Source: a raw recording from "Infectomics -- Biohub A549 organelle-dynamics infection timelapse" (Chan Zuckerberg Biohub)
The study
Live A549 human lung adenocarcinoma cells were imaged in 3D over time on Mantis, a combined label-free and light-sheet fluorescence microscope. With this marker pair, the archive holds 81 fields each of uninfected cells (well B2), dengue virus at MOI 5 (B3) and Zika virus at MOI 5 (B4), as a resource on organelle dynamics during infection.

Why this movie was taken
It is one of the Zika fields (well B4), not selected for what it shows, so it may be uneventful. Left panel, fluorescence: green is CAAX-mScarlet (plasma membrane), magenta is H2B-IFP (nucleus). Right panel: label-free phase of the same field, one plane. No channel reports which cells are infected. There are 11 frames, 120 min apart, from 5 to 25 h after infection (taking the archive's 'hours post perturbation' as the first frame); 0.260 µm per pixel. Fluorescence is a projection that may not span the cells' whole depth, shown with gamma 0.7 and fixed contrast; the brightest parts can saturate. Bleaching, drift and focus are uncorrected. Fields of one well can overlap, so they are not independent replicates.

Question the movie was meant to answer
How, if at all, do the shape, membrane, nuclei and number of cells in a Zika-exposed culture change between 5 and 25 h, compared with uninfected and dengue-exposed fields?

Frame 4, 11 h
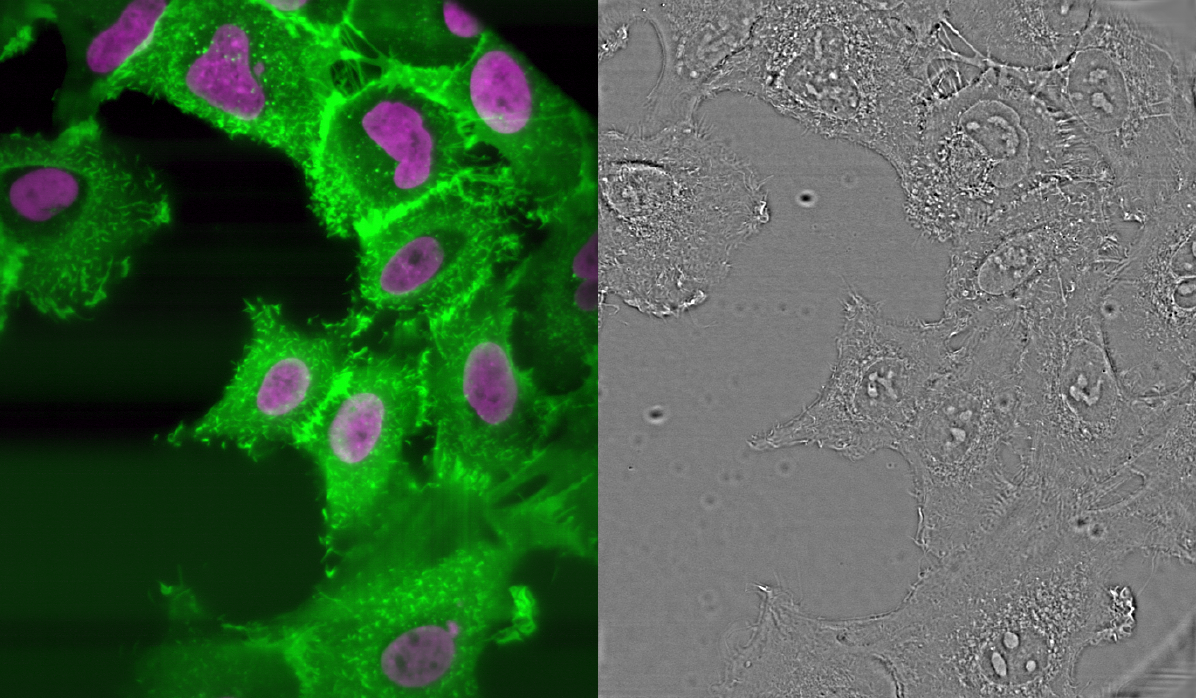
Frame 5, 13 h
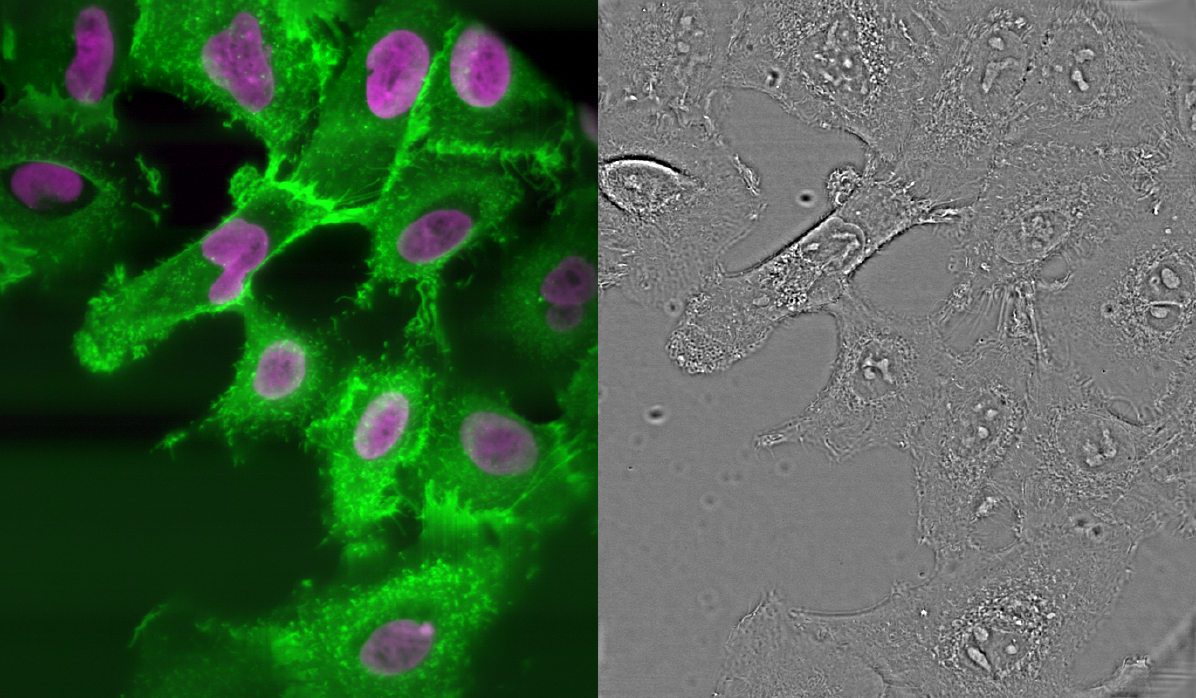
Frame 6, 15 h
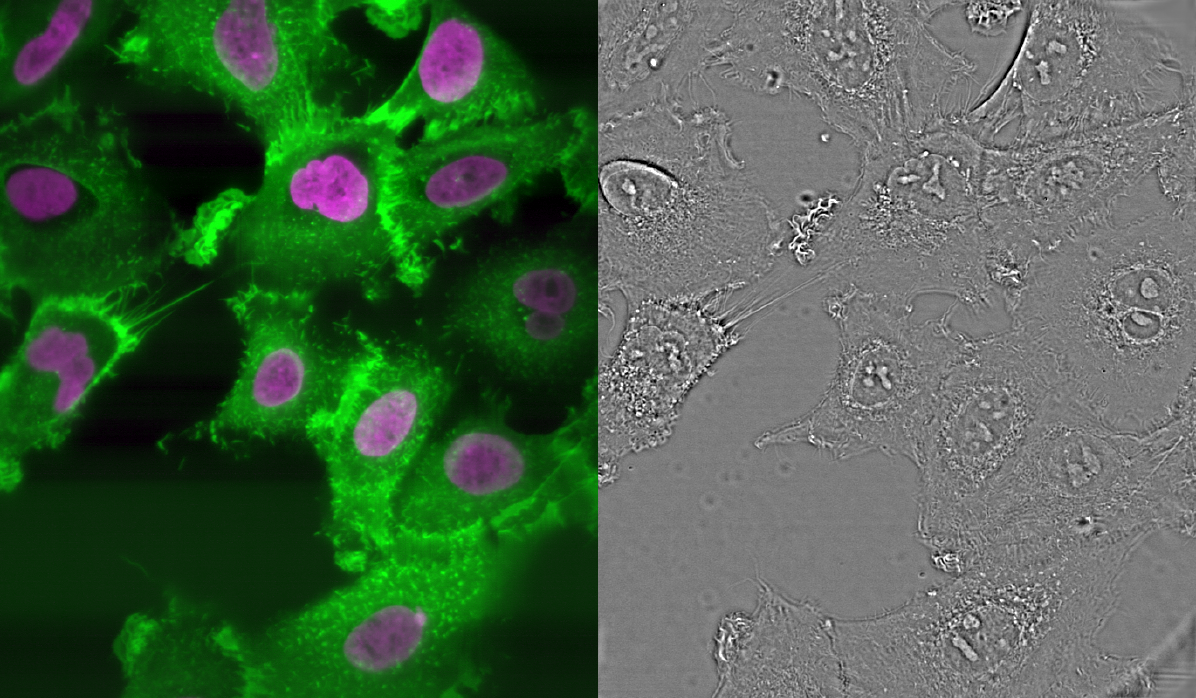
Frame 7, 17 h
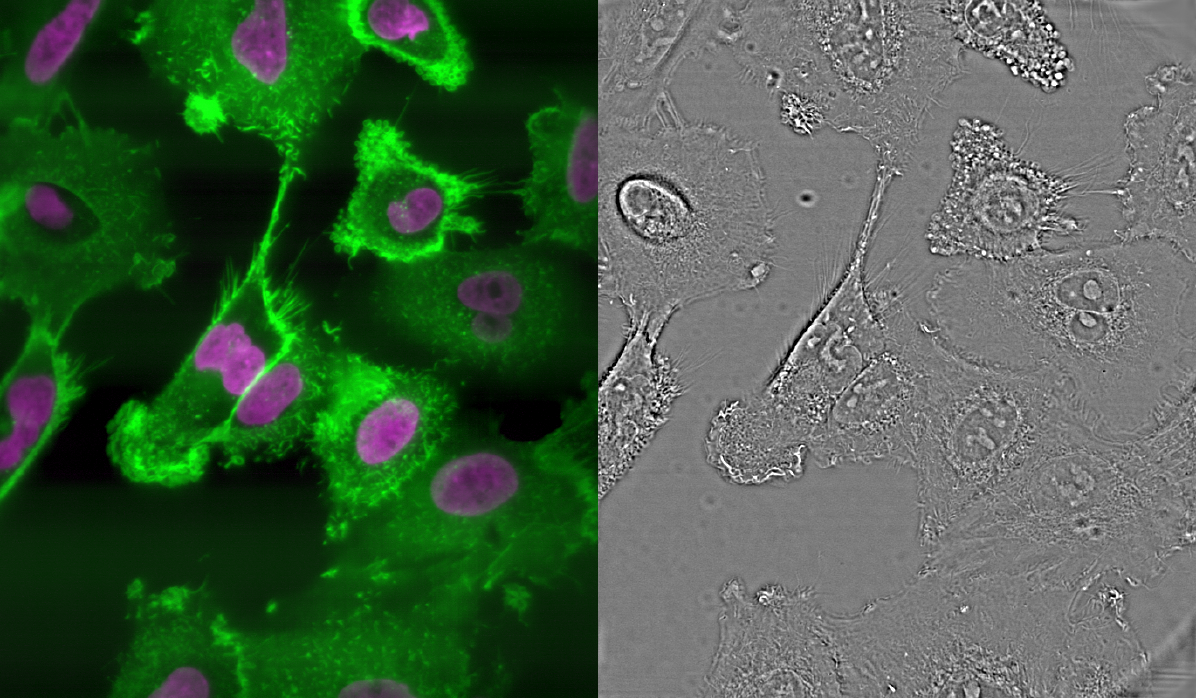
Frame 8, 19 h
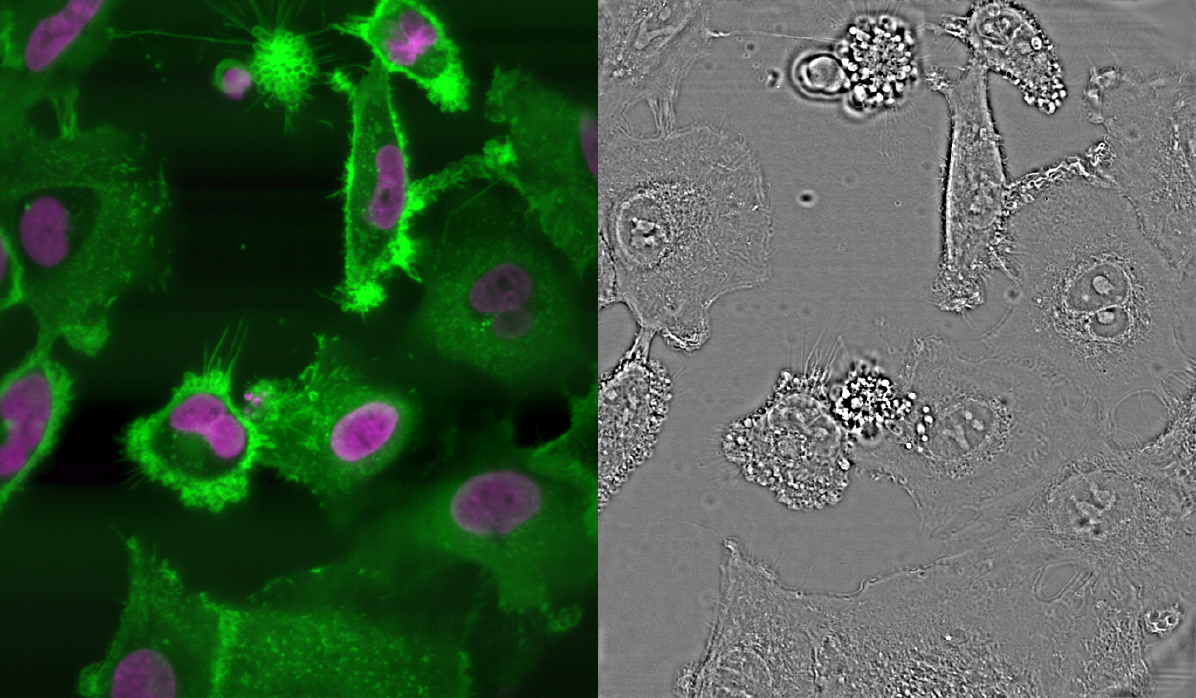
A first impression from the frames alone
Several nuclei cup a round granular body. Frames: in separate cells, an indented nucleus faces a rounded granular area in phase, edged with CAAX puncta in the 23 h cell. Established elsewhere: Zika replication vesicles gather on one side of the nucleus in most infected A549 cells by 24 h (PMC13288479). Inference: a compact viral replication area may be pressing on the nucleus and be visible without a label. The 11 h case is early, a notched nucleus already exists at 5 h, and a normal centrosome-Golgi area could look alike.

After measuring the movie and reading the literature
Indented nuclei cup a disc in Zika-exposed cells
In three Zika-exposed fields 13 of 34 followed nuclei were persistently indented late on, against 1 of 25 uninfected and 1 of 16 dengue-exposed, and a few curved around a round patch beside the nucleus whose nature, viral or normal, was not tested.

The tests that would identify the body, stains for virus, ER, Golgi and centrosome in the same cells, cannot be run here, and the phase-granularity test that could be run did not separate Zika from controls. The interpretation is therefore undecided.

The shape itself is there. All three named cells have an indented or flattened nucleus facing a body: a granular area at 11 h, a disc in the migrant at 19 and 25 h (less clear at 21 and 23 h), and an oval body edged with CAAX puncta at 23 h. The discs have little H2B and are about 7 µm wide. They are not coarser in phase than the nearby cytoplasm (0 of 5) and CAAX is brighter in only 1 of 5. 'Granular body' is thus partly right: the body is visible by eye as a rounded island, but not by those measures.

Indented nuclei are commoner in the Zika fields opened: 13 of 34 tracks late in the movies, against 1 of 25 uninfected and 1 of 16 dengue-exposed. The main field, where the finding was made, supplies 6 of 7; without it the count is 7 of 27, p about 0.05 against uninfected. In shuffled crops I scored a body at the notch in 4 of 28 Zika, 0 of 28 uninfected and 0 of 28 dengue, but all four come from field 008006 and one may be a depth effect. Some excess exists already at 5-11 h (6/32 against 2/23). With one well per condition, crowding or stress could cause part of it.

Could the projection have made it? For faint crescent nuclei, yes. For the best examples it is unlikely, because the phase plane shows the same nuclear border as the H2B projection. The solidity measure also catches dying, dividing and touching nuclei.

The best explanation, at about even odds, is the known Zika replication compartment. In A549 cells replication vesicles gather at one side of the nucleus at the microtubule-organising centre, and in other human cells a rounded ER compartment forms beside the nucleus. A normal centrosome-Golgi-vimentin centre is the main rival. Whether the body pushes the nucleus or fills an existing dent is untested.

The record reports nothing on this. The nearest opened paper, PMC13288479, has the one-sided clustering but no text match for nuclear indentation. What might be new is only the live, label-free pairing of indented nucleus and body. Next: stain these markers after imaging and score all 243 fields blind, including the earliest frames.

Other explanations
1. Ordinary centrosome-Golgi-vimentin centre at a nuclear concavity (about 0.3). For: present in all cells (established knowledge); puncta suit Golgi or endosomes; vimentin gathers at nuclear concavities in a breast-cancer line (abstract); notch side is also granular in dengue, 8 of 8. Against: body scored 0/28 and 0/28 in controls.
2. Nuclear shape altered by sparse culture, migration, blebbing or stress in well B4, without a causal body (about 0.15, can coexist). For: sparse main field with dying cells, 6/7 tracks indented; early excess 6/32 vs 2/23. Against: more crowded 008006 still shows cups.
3. Projection or focus artefact (about 0.05 overall). Likely enough for crescent nuclei with faint H2B (main left edge 23-25 h; 008006 at 21 h); unlikely where the phase nuclear border follows the H2B border.
4. Vacuole or engulfed corpse: one uninfected nucleus is dented by a smooth refractile sphere, unlike the discs.

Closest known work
Nearest: PMC13288479 (opened): Zika and West Nile replication vesicles cluster on one side of the nucleus at the MTOC in A549, with a vimentin cage. The time course I read (~16% of infected cells by 16 hpi, ~65% by 24 hpi) is for West Nile Eg101, so the first reader's 'most Zika-infected A549 by 24 h' was not verified in the passages read. Differs: fixed and stained; no text match for indent, kidney, deform or concav.
PMC13517270 (opened): toroidal Zika compartment beside the nucleus around the centrosome, Golgi at its surface; SNB-19/HEK, stained; no match for nuclear-shape words.
PMC10754076 (opened): live ER imaging of perinuclear Zika compartments, 50-300 µm², HeLa; no match for nuclear-shape words.
PMC10766649 (opened): SUN2 and cytoskeleton in flavivirus infection; no nuclear-shape passage matched.
PMC3447744 (abstract): cytomegalovirus kidney-shaped nucleus around a juxtanuclear assembly body; same geometry, unrelated virus.
PMC5915449, PMC8435300 (abstracts): Zika perinuclear factories by EM. PMC11647624 (abstract): vimentin at nuclear concavities without virus.
Left as possibly new: only the live, label-free association of an indented nucleus with such a body in Zika-exposed A549.

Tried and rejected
Phase granularity at the notch as a Zika signal: not supported (1.18 Zika, 1.17 dengue, 1.04 uninfected; Zika vs uninfected p=0.29). Disc brighter in CAAX: only 1 of 5. Disc coarser in phase than its annulus: 0 of 5 beyond a tie. Left-edge crescent as best example: set aside as possible depth effect. The low-solidity set includes fragmented, mitotic and touching nuclei, so its rates are not cup counts. First run of the granularity statistics stopped on a code error; the rerun grouped cells by a coarse position grid, not tracks. The late rise in Zika was not tested formally.

